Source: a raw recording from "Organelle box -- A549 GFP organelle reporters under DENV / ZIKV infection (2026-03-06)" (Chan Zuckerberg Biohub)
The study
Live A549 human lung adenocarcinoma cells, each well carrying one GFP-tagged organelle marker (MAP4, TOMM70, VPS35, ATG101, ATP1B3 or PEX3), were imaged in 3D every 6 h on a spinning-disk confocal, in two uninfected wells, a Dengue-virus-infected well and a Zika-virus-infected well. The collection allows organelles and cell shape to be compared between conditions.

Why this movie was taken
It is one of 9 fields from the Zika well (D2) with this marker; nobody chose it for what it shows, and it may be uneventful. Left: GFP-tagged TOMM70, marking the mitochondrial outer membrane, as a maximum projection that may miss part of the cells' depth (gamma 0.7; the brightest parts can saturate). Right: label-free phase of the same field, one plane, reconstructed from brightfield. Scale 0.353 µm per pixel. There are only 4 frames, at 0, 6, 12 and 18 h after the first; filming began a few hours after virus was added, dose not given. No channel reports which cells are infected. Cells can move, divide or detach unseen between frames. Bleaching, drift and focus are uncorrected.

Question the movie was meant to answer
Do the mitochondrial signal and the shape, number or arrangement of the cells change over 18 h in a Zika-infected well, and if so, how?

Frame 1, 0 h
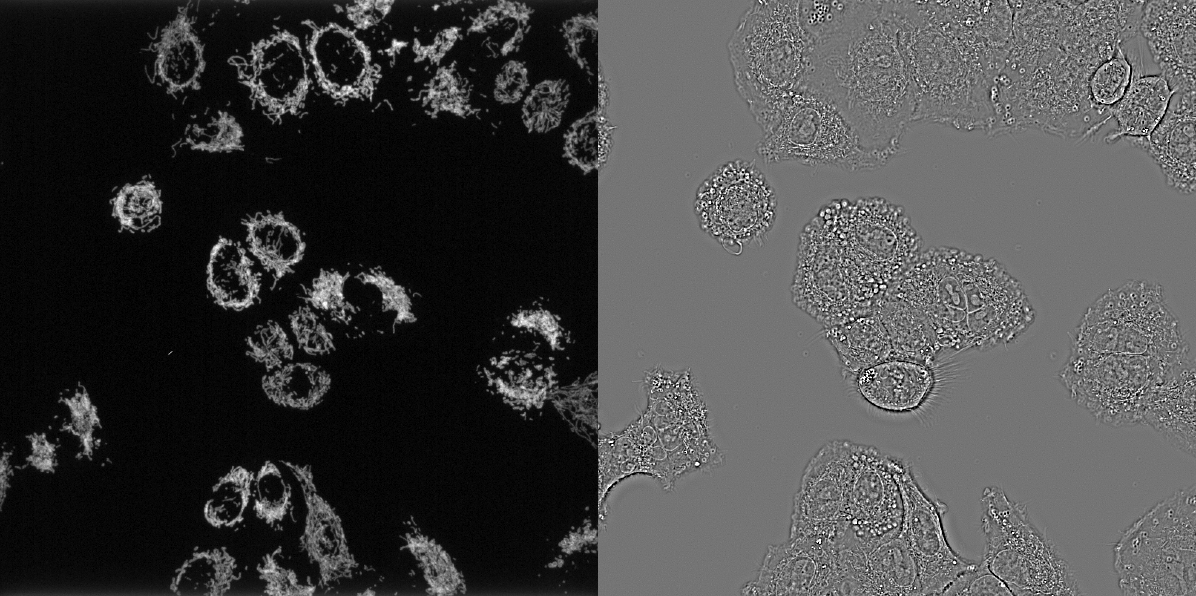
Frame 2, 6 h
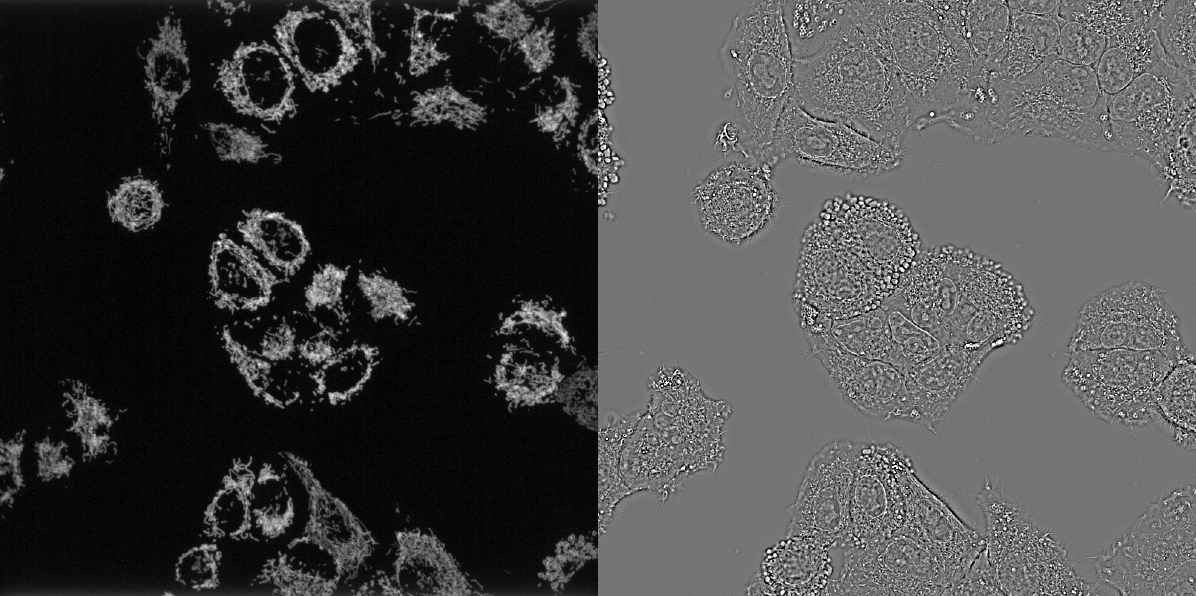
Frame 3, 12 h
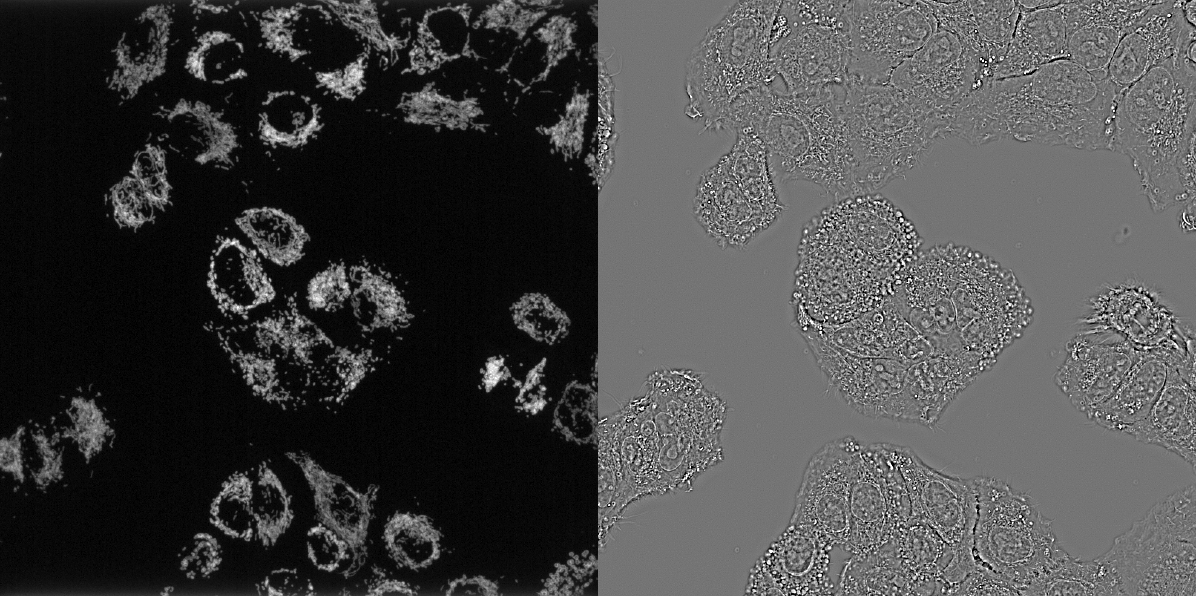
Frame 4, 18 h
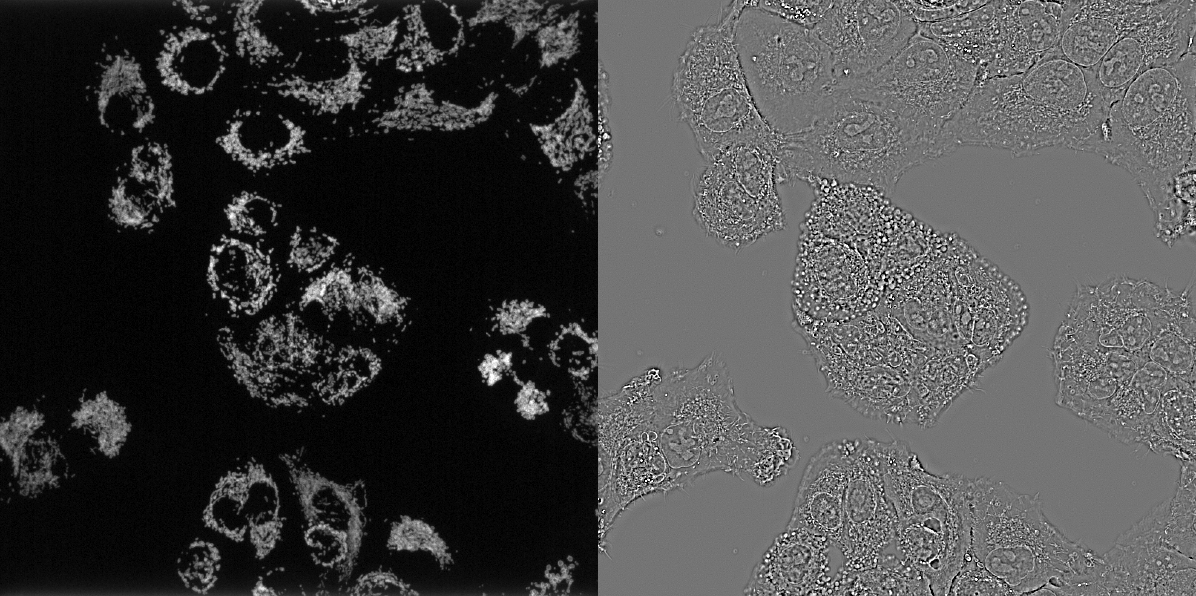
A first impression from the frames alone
Neighbouring cells fragment their mitochondria at different times. The lower central-island cells hold short pieces by 6 h. One vesiculated upper cell is beaded by 12 h, and the isolated pair and an upper-island ring follow by 18 h. The elongated lower-island cell keeps a fine, dense network throughout. Cells sharing medium and light exposure therefore switch at different times. Asynchronous infection, different viral loads, cell-cycle stage or pre-existing metabolic state could each set the timing. Infection is unmarked, so the link to Zika is inference, supported by the smaller rise in uninfected fields reported in the notes.

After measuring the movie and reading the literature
Zika-well mitochondria fragment; staggered timing remains unproven
In a well given Zika virus, thread-like mitochondria in many lung cancer cells break into short beads over 18 hours, and by eye neighbouring cells do this at different times, but measurement in this field cannot tell staggered timing from one shared change.

The test this claim needs came out against it or too weak. If neighbours switch at different times, their rises should differ; across 8 tracked regions of this field they do not (heterogeneity p 0.51-0.98). All fit one shared rise, including the elongated cell said to be spared. With errors of 0.014-0.031 per region, this does not prove synchrony.

What is seen: mitochondria begin as threads and many become short beads. By eye, 4 of 8 regions shorten at readable and different times: lower central cells by 6 h, an upper central cell at 12 h, an upper ring at 12-18 h and the isolated upper-left cells at 18 h. One of 8, the elongated cell, stays a fine mesh apart from its tips; 3 of 8 cannot be timed. I drew these regions unblinded, and the ring's identity between frames is uncertain.

The overall shift is firmer. Bead score rises in 3 of 3 Zika fields, all one well, and in 0 of 3 uninfected fields from two wells; objects with high scores go from 22% to 66% against 22% to 21%. The best staggered example is one pair in ZIKV_7: one cell's score jumps between 6 and 12 h (z 4.5) while its neighbour's does not. I picked it after looking, the neighbour's score rose earlier, and their total rises do not differ (z 1.2).

More evidence speaks against staggering as an infection sign. Score spread between objects is no wider in Zika fields than uninfected ones. One uninfected field holds a beaded pair beside threaded cells from 0 to 18 h, so mixed neighbours alone mean nothing. The score also fails on that pair, which it rates low, and so under-reports some beads.

Could the imaging make this? Brightness, saturation and sharpness are stable, so bleaching or defocus is unlikely to create beads. The maximum projection can hide beads in dense cells or miss depth, and could create apparent differences in timing between cells; it is less likely to raise all three Zika fields while leaving three controls flat. Six-hour sampling hides divisions: one lower central cell is rounded at 0 h and appears as two by 6 h.

Asynchronous infection remains the likeliest cause if the stagger is real, but infection, load and mechanism are untested. Nearest paper opened, PMC7785723, already shows fragmentation graded by viral protein in fixed cells; PMC9640912 times Dengue and the ER live per cell. Only live timing of mitochondria per A549 cell would be new, and it is not established. Viral staining and finer sampling would decide it.

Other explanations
1. One shared, gradual change plus different starting shapes and visibility (dense or thick cells hide beads in projection): 30%. For: all tests of region differences; the elongated cell started lowest (0.136) and rose equally. Against: the ZIKV_7 jump in one of two cells that look alike at 0-6 h, and long well-resolved threads there at 18 h.
2. Pre-existing cell state or clone: 15%. For: an uninfected pair is beaded from 0 to 18 h beside threaded neighbours. Against: the ZIKV_7 cells looked alike at first.
3. Marker brightness or light damage: 5%. Score against brightness in Zika objects: rho -0.02, 0.33 (p 0.002), 0.21 (p 0.049), 0.13; positive at two times, so not fully excluded. Uninfected fields do not rise.
4. Division or other causes: 5%. One lower central cell is rounded at 0 h and appears as two flat cells at 6 h.
A well effect other than virus could underlie the mean shift under any of these and cannot be excluded with one Zika well. Spatial clustering: neighbour similarity p 0.34, 0.039, 0.066, 0.016 here, absent in ZIKV_7 and ZIKV_0, uncorrected.

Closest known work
Nearest: PMC7785723 (opened): fixed human neural stem cells and SNB-19 at 24 h; mitochondria fragment in ZIKV-positive cells and severity rises with viral protein per cell. Same: Zika-linked, graded between cells. Differs: other cells, fixed, no timing within a cell.
PMC10539660 (opened): JEG-3, MOI 10, shortened round mitochondria from 4 h, fission through NS4A/Drp1. Same: Zika time series. Differs: fixed; passages read do not treat staggered neighbours.
PMC7381349 (opened): more fragmentation in infected RPE cells, fixed at 48 h. Differs: one time point.
PMC9640912 (opened): live DENV reporter in U2OS, half-maximum time per infected cell (n=23) with ER expansion. Same: per-cell flavivirus timing. Differs: ER, Dengue.
PMC10627821 (opened): EMCV infections in HeLa do not start or progress together. Same: asynchrony. Differs: virus and readout.
PMC4696832 (abstract only): DENV protease cleaves mitofusins.
Left as new: only live timing of mitochondrial fragmentation per A549 cell, which is not established here.

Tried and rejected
Per-cell skeleton end density scored the thread-like elongated cell at 43 and visible bead rings near 31, against the eye, and was rejected; object length follows merged networks and was not used. The bead score is itself imperfect: the plainly beaded uninfected pair scores 0.178 at 18 h, below its 0.218 at 0 h, and the score falls in the lower central cells at 18 h (0.268 to 0.232) though they still look beaded, so it misses swollen or crowded beads. Regions are hand-drawn and unblinded, and ZIKV_7 values vary a little with the box drawn. Watershed objects are not verified cells. A check's printout was cut; fields were re-measured in a check. A folder other10, which I had not opened, was present; I listed its file names and used no data from it. Marker brightness and clustering as timers: no consistent support.
Not possible: viral stain, z-stacks, finer time steps, a second Zika well.

